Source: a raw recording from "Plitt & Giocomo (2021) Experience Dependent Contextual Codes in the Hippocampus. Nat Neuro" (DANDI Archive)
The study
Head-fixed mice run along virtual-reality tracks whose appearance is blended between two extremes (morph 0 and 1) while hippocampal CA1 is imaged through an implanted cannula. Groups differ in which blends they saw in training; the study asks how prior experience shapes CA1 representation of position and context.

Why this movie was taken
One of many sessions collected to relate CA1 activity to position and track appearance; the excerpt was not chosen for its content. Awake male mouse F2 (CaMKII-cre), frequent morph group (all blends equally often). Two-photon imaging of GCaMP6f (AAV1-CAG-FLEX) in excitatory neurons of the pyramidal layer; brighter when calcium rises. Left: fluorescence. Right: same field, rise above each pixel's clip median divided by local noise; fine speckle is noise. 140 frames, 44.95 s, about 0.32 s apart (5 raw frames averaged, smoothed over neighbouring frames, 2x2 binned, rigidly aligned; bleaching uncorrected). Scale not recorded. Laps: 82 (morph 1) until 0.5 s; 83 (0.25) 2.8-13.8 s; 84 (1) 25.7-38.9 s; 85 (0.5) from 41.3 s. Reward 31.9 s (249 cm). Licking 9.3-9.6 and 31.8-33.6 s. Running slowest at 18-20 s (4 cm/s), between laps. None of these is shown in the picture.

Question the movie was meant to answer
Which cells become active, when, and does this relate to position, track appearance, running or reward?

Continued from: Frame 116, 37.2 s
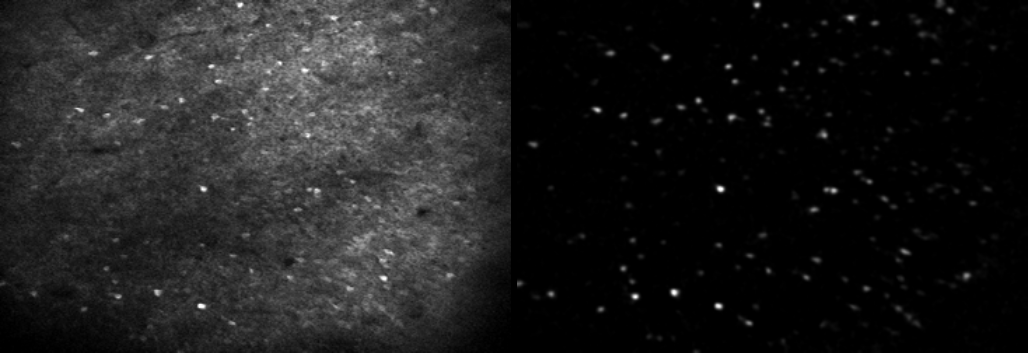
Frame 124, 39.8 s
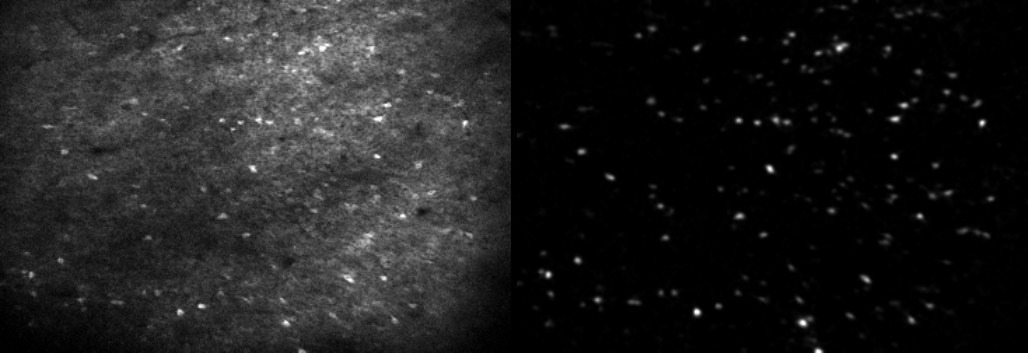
CA1 recruits a tight group of neighbouring pyramidal cells near the end of lap 84, then replaces most of its bright set as the mouse leaves the track (38.9 s). Between 37.5 and 38.2 s a curved chain of somata lights up where one or two cells had been active. Its members stay bright to 38.8 s with shifting balance, and they are fading by 39.5 s. Such close timing suggests shared input, though neighbours with overlapping fields would look similar. The chain rises before the lap ends, so leaving the track cannot have triggered it. One soma beside it builds from 38.2 s and is still strong at 39.8 s, probably through repeated bursts.

Part of the lap-end set has been active before. The large elongated soma that was bright at the end of lap 82, also morph 1, fires again at 38.2-39.8 s in the same place, with a few weaker companions. The sets at these two lap ends are more alike than expected by chance (correlation about 0.2), whereas the end of lap 83, at morph 0.25 and similar speed, does not resemble lap 82's (about 0). This fits late-track cells selected by appearance, though it rests on a few cells and one pass each.

Several late-lap cells are lost by 39.5 s, while others come on, including a compact cluster. By 39.8 s a row of somata is clear. It lies close to the row that lit after lap 83, but most of its members are different cells, so it gives little sign of a shared lap-end signal.

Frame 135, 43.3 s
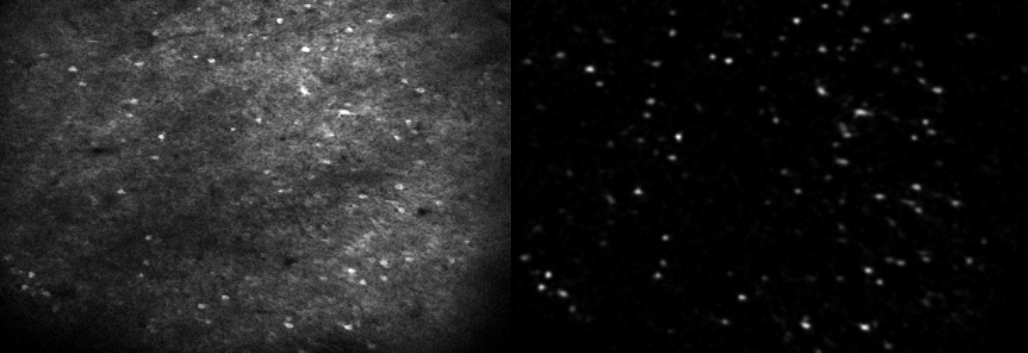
CA1 turns over most of its bright set around entry to lap 85 (morph 0.5, from 41.3 s), again without a synchronous burst at entry. Most of the row seen at 39.8 s drops out by 41.1 s, but one member strengthens by 40.4 s and stays bright to 42.0 s, probably through repeated bursts. Two distant somata also become strong by 40.4 s, and another by 41.1 s, so the new lap did not trigger them; they fade at different rates after entry.

Better candidates for start-of-track fields come on later. A tight cluster emerges at 42.0 s and strengthens by 42.7 s, when three nearby somata brighten together, then dim slightly. An elongated soma and another close by, both faint at 42.7 s, are clear by 43.3 s.

The published study reports graded CA1 change across blends in frequent-morph mice. Matched by location in the field, these early-track cells barely overlap with those active on the same stretch of lap 83 (morph 0.25) or lap 84 (morph 1). A separate map for this blend would look like this, but so would cells that fire on only some laps, and another morph 0.5 lap would be needed to tell.

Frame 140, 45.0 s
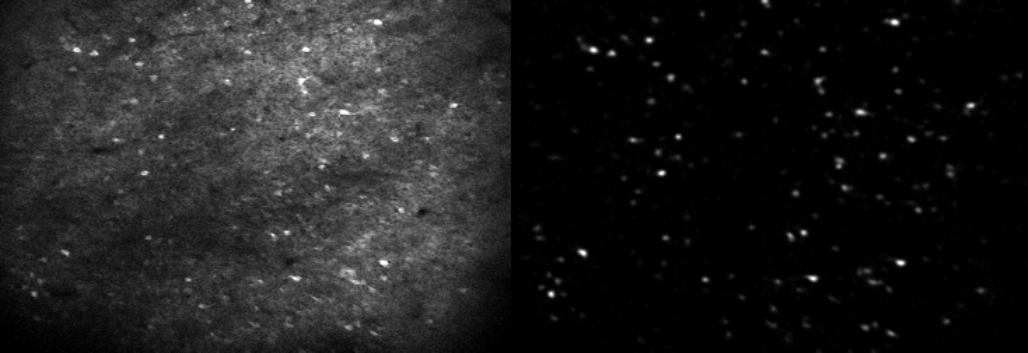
CA1 brings in another staggered set of pyramidal cells early in lap 85, with appearance held at morph 0.5, so this exchange needs no further context change. Two well-separated somata, faint at 43.3 s, are strong by 44.0 s and stay bright to the end, probably through repeated bursts. Another peaks around 44.0 s and wanes by 44.3 s, as a small companion touching it becomes clear. Several neighbours appear together at 44.0 s and strengthen by 44.6 s, perhaps through shared input, while further isolated cells come on only at 44.3-44.6 s. The elongated soma bright at 43.3 s persists. The last two frames barely differ, probably because smoothing has fewer neighbours there.

Across the clip, sparse, sequential activity on the track fits place coding, and no layer-wide burst marks reward or lap entry. Similar turnover between laps shows that track position is not the only driver. Matched by location, cells active at the same position hardly overlap between laps at different blends, whereas the ends of the two morph 1 laps share a few. That favours remapping with appearance, but one pass per blend cannot exclude cells that skip laps.

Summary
CA1 pyramidal neurons represent an experience through a small, changing set of active cells. Bursting admits calcium, GCaMP6f brightens, and the signal fades over about a second or more as calcium clears. In other work, CA3 and entorhinal input select the active cells, inhibition keeps them few, and context changes can remap them.

Here scattered somata handed activity on throughout. During lap 83 (2.8-13.8 s, morph 0.25) and lap 84 (25.7-38.9 s, morph 1), cells came on in staggered order while appearance stayed fixed, and touching neighbours often differed in timing. Between laps the exchange continued. As running fell to about 4 cm/s, the number of active cells rose by about half (17.8-18.4 s), few new ones joined for two seconds, and nearly half of the set was still bright at 20.7 s. Turnover resumed at 14-15 cm/s, and the set nearly halved as the mouse ran fast into lap 84 (26.5-28.5 s). Around reward (31.9 s) the active set grew by about two thirds, beginning before reward as the mouse slowed, and part of it was held while the mouse stayed near 250 cm. A curved chain of neighbours lit near the end of lap 84 (37.5-38.8 s), and new cells came on early in lap 85 (41.3-45.0 s, morph 0.5).

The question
The movie answers this partly. Active cells are sparse and come on in turn. Within laps this fits place fields and needs no appearance change, but activity between laps (14.2-25.2 s) shows that track position is not the only driver.

Running matters for the pace: cells active at low speed stayed bright longer (median about 2.3 s below 15 cm/s, 1.3 s above 45 cm/s), and four of the six recordings examined from this study show slower turnover at lower speed. More cells at low speed is not general, since other mice did not show it consistently.

For appearance there is an indication. Sets at matched positions in laps 83 (morph 0.25) and 84 (morph 1) hardly overlapped. The ends of laps 82 and 84, both morph 1, resembled each other (correlation about 0.2), but the end of lap 83 did not resemble that of lap 82. In a recording from another mouse, two laps at the same morph repeated much of their pattern (about 0.4), a lap at a different morph almost none. Remapping with appearance fits, but this clip holds no two full laps at one morph, so cells that skip laps remain possible. Reward or lick cells are possible (32.0-33.6 s), but many rises came first (from 31.4 s).

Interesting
1. Neighbouring cells lit within about a second in a row (14.2-15.5 s) and a chain (37.5-38.8 s). Across the clip, however, pairs were only weakly alike within about three soma widths and no more than chance beyond, and signal spread could explain much of that. A study in freely moving mice found no clustering of place fields (PMC12933062). Locally shared input is therefore possible but confidence is low. Test: repeat with neuropil correction and unmixed somata over many laps.

2. During the slowest running (18.4-20.7 s) many cells stayed bright for two seconds or more, yet about two fifths of the set was lost by 20.0 s while the mouse covered only a few centimetres. Neither pure distance nor pure time fits; a mixture, or a low-speed state that includes ripple-related activity, could. The persistence is fairly certain, the cause is not. Test: vary speed between laps, fit time, distance and speed models, and record ripples electrically.

3. A large elongated soma and a few weaker cells were active at the end of both morph 1 laps (0.0-1.9 and 38.2-39.8 s) but not at the end of the morph 0.25 lap, at similar speed. They may signal late track in one appearance only. Confidence is moderate that the main cell is the same, low that appearance is the cause; the strongest cell carries much of the similarity and also fired at 19.1-19.7 s. Test: follow these cells over many lap ends at every morph.

